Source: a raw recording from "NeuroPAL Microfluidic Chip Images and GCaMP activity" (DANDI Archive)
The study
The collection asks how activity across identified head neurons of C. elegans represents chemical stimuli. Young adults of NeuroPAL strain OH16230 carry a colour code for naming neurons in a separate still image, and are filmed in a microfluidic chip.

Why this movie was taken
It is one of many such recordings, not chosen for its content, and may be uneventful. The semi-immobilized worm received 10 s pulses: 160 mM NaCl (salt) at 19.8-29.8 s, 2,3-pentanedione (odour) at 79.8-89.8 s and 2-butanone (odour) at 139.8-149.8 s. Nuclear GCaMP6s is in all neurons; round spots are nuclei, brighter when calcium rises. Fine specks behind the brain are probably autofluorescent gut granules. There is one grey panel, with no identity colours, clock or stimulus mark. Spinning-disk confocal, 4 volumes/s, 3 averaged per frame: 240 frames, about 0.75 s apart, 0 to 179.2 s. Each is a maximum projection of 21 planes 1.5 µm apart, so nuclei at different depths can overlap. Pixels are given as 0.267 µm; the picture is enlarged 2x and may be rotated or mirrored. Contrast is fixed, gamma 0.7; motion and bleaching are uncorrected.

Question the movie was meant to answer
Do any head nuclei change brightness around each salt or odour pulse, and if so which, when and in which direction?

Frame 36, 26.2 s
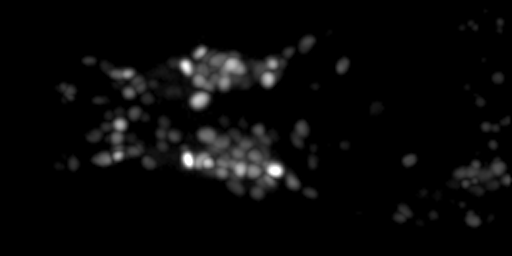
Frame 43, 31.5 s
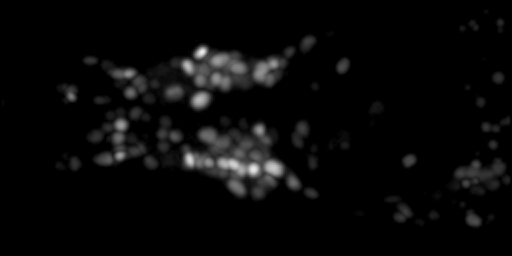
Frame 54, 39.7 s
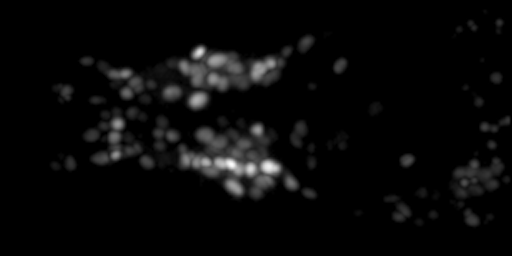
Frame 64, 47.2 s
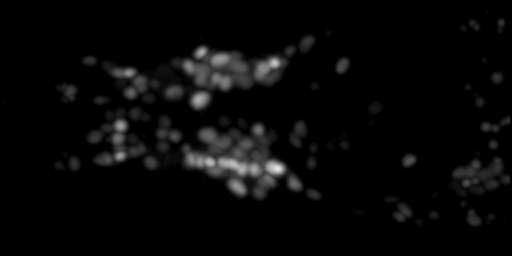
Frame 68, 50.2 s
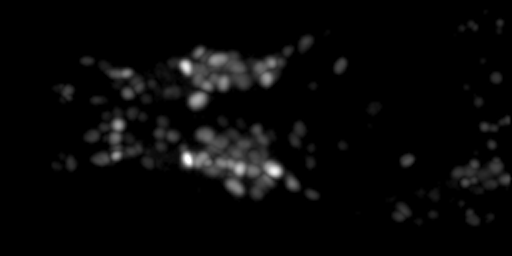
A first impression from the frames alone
A left-right pair brightens late around all three stimuli but not in the stimulus-free high state. Seen: measured against the corridor oval cell and the row's posterior cell, the same two positions are raised at 25.5-26.2 s (late salt), from about 89-91 s with a maximum near 97 s (end of and after pentanedione), and at 148.5-150.7 s (late butanone). Both look dim at 15-20 s and at 51-66 s, when the network is in the same high state without a recent stimulus. The notes treated the salt and post-pentanedione events separately and did not link the butanone one. Inference: this may be a delayed second-layer pair that needs both a recent stimulus and the high state, or slow sensory off/adaptation cells. The lag varies (about 5, 10-17 and 8 s after onset), which argues against simple sensory transduction. In salt, a second overlapping nucleus complicates the reading on the opposite side.

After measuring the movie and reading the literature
Matched left-right nerve cells brighten after three stimuli
In one worm, one nerve cell nucleus on each side of the head brightened together in 3 of 3 chemical pulses and hardly changed in two stretches of similar brain activity without a stimulus, but chance timing is not fully excluded and no other worm clearly showed the same pair.

What is missing comes first. Naming the cells and separating depths in 3D could not be done. The whole-selection timing test came out only weakly in favour: 11 % of false stimulus phases give as many qualifying nuclei as the true one, and 5 of 75 give a correlated left-right pair. Repeats in other worms are at chance.

What is seen in this worm is nevertheless what the first reader described. One nucleus in each ganglion rises in 3 of 3 pulses. After registration and bleach correction the PD and butanone difference images point to the same spot on each side. Ranked by the weakest of three late rises, these two nuclei are the top two of 63, at 38-80 %, against 6-15 % in the stimulus-free high state. In both stimulus-free high-state stretches the pair is low, 0.74 and 0.84, against 1.22, 1.72 and 1.46 in the events. The two traces agree at r = 0.82 with no lag and hardly follow the main network component.

The word 'late' needs narrowing. Half-rise is about 3 s after salt onset, 11-12 s after PD onset and 7-8 s after butanone onset. Salt is the weakest event: the nucleus opposite the row is overlapped by a strong salt-responding neighbour, and the partner was already creeping up before the pulse. The partner also has an unstimulated bump at 112-118 s that the other side lacks.

Could the movie's making have produced it? The maximum projection can mix depths and clearly affects salt on one side. Three-frame averaging (0.75 s) is too short to create delays of 7-12 s. The excerpt holds one pulse of each stimulus and few state changes, which is why chance remains a rival.

The requirement for both a stimulus and the high state stays open. It fits the PD response, which builds as the high state returns at 87-88 s, but rests on three events. Five other worms gave 0 demonstrable pairs; single lookalike nuclei in two of them are no more common than at false phases.

Committed reading: probably a bilateral, slow or indirectly driven chemosensory or first-layer class, in this worm; cause untested. The nearest opened paper, PMC4577979, already shows slow secondary neurons (ASEL, AWB) recruited by AWC and AWA. What is left as new is one unnamed pair rising in salt and two odours with different delays. The source papers could not be found and may already plot it.

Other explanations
1) Pair needing both a recent stimulus AND the high state (first reader), about 20 %. For: after PD the pair's half-rise (90-92 s) follows re-entry at 87-88 s, and 2 of 2 unstimulated high states are flat. Against: V1 starts about 85 s, before that half-rise; one worm, three events. The opposite network states at salt and butanone in rec_16006539 would count against it, but that nucleus may be two cells, so this is weak. 2) Spontaneous or slow activity of a left-right pair that happened to line up with the pulses, about 20 %. For: 11 % and 5 of 75 false-phase results, V1 bump at 112-118 s. Against: single-trace phase ranks 1 and 3 of 80. 3) Sensory off or adaptation cell, about 10 %. For: PD peak 6-9 s after removal. Against: salt and butanone rises begin and largely peak inside the pulse. 4) Projection overlap, spill-over or motion producing the whole result, about 5 %. Overlap affects salt in particular; the PD and butanone spots are compact and V1 is far from D2.

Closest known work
Nearest: PMC4577979 (passages opened): secondary olfactory neurons ASEL and AWB are recruited by AWC and AWA; ASEL peaks 5.5 s after stimulus change against 1-2 s for the others, and AWB rises on odour removal. Same kind: slower, indirect chemosensory response. Differs: benzaldehyde, 2 min stimulus, identified single cells. Left as new: only the same unnamed left-right pair rising in salt and two odours with different delays in one worm. PMC13690342 (passages opened): NeuroPAL imaging with 1-octanol; many sensory neurons and AIA and SAA are driven, AWC is an off cell, AIB, AIY and AIZ show no detectable sensory drive. Differs: one odour, no delayed pair in the passages read. PMC6894930 (passages opened): AIA response reliability and latency depend on combined sensory input; differs: diacetyl and optogenetics. PMC8367385 (passages opened): NeuroPAL identities, no chemical responses found. Lin et al. 2023 is cited in a check but was not opened.

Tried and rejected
Claim withdrawn after a further test: an earlier draft counted nuclei in two or three other worms as repeats, and used rec_16006539 as evidence against state gating; a check shows such nuclei appear at chance rate and that the rec_16006539 nucleus may be two cells. Fixed-window phase scores there were also weak: -0.01 (rank 8 of 80) in rec_16006539 and 0.08 (rank 4) in rec_16006541; only rec_16006537 ranked 1, with score 0.38, and no left-right mate. Alternative row candidate at (252,170): follows the low state and correlates with D1 at 0.19, so not the mate. Undetrended D1 correlations with many dim row pixels came from the shared bleach trend. First scans of other movies were dominated by empty-background points and one failed by division by zero; repeated with floors. Candidates in rec_16006540 and rec_16006554 have low phase scores (-0.02 and 0.06) or follow the main component.

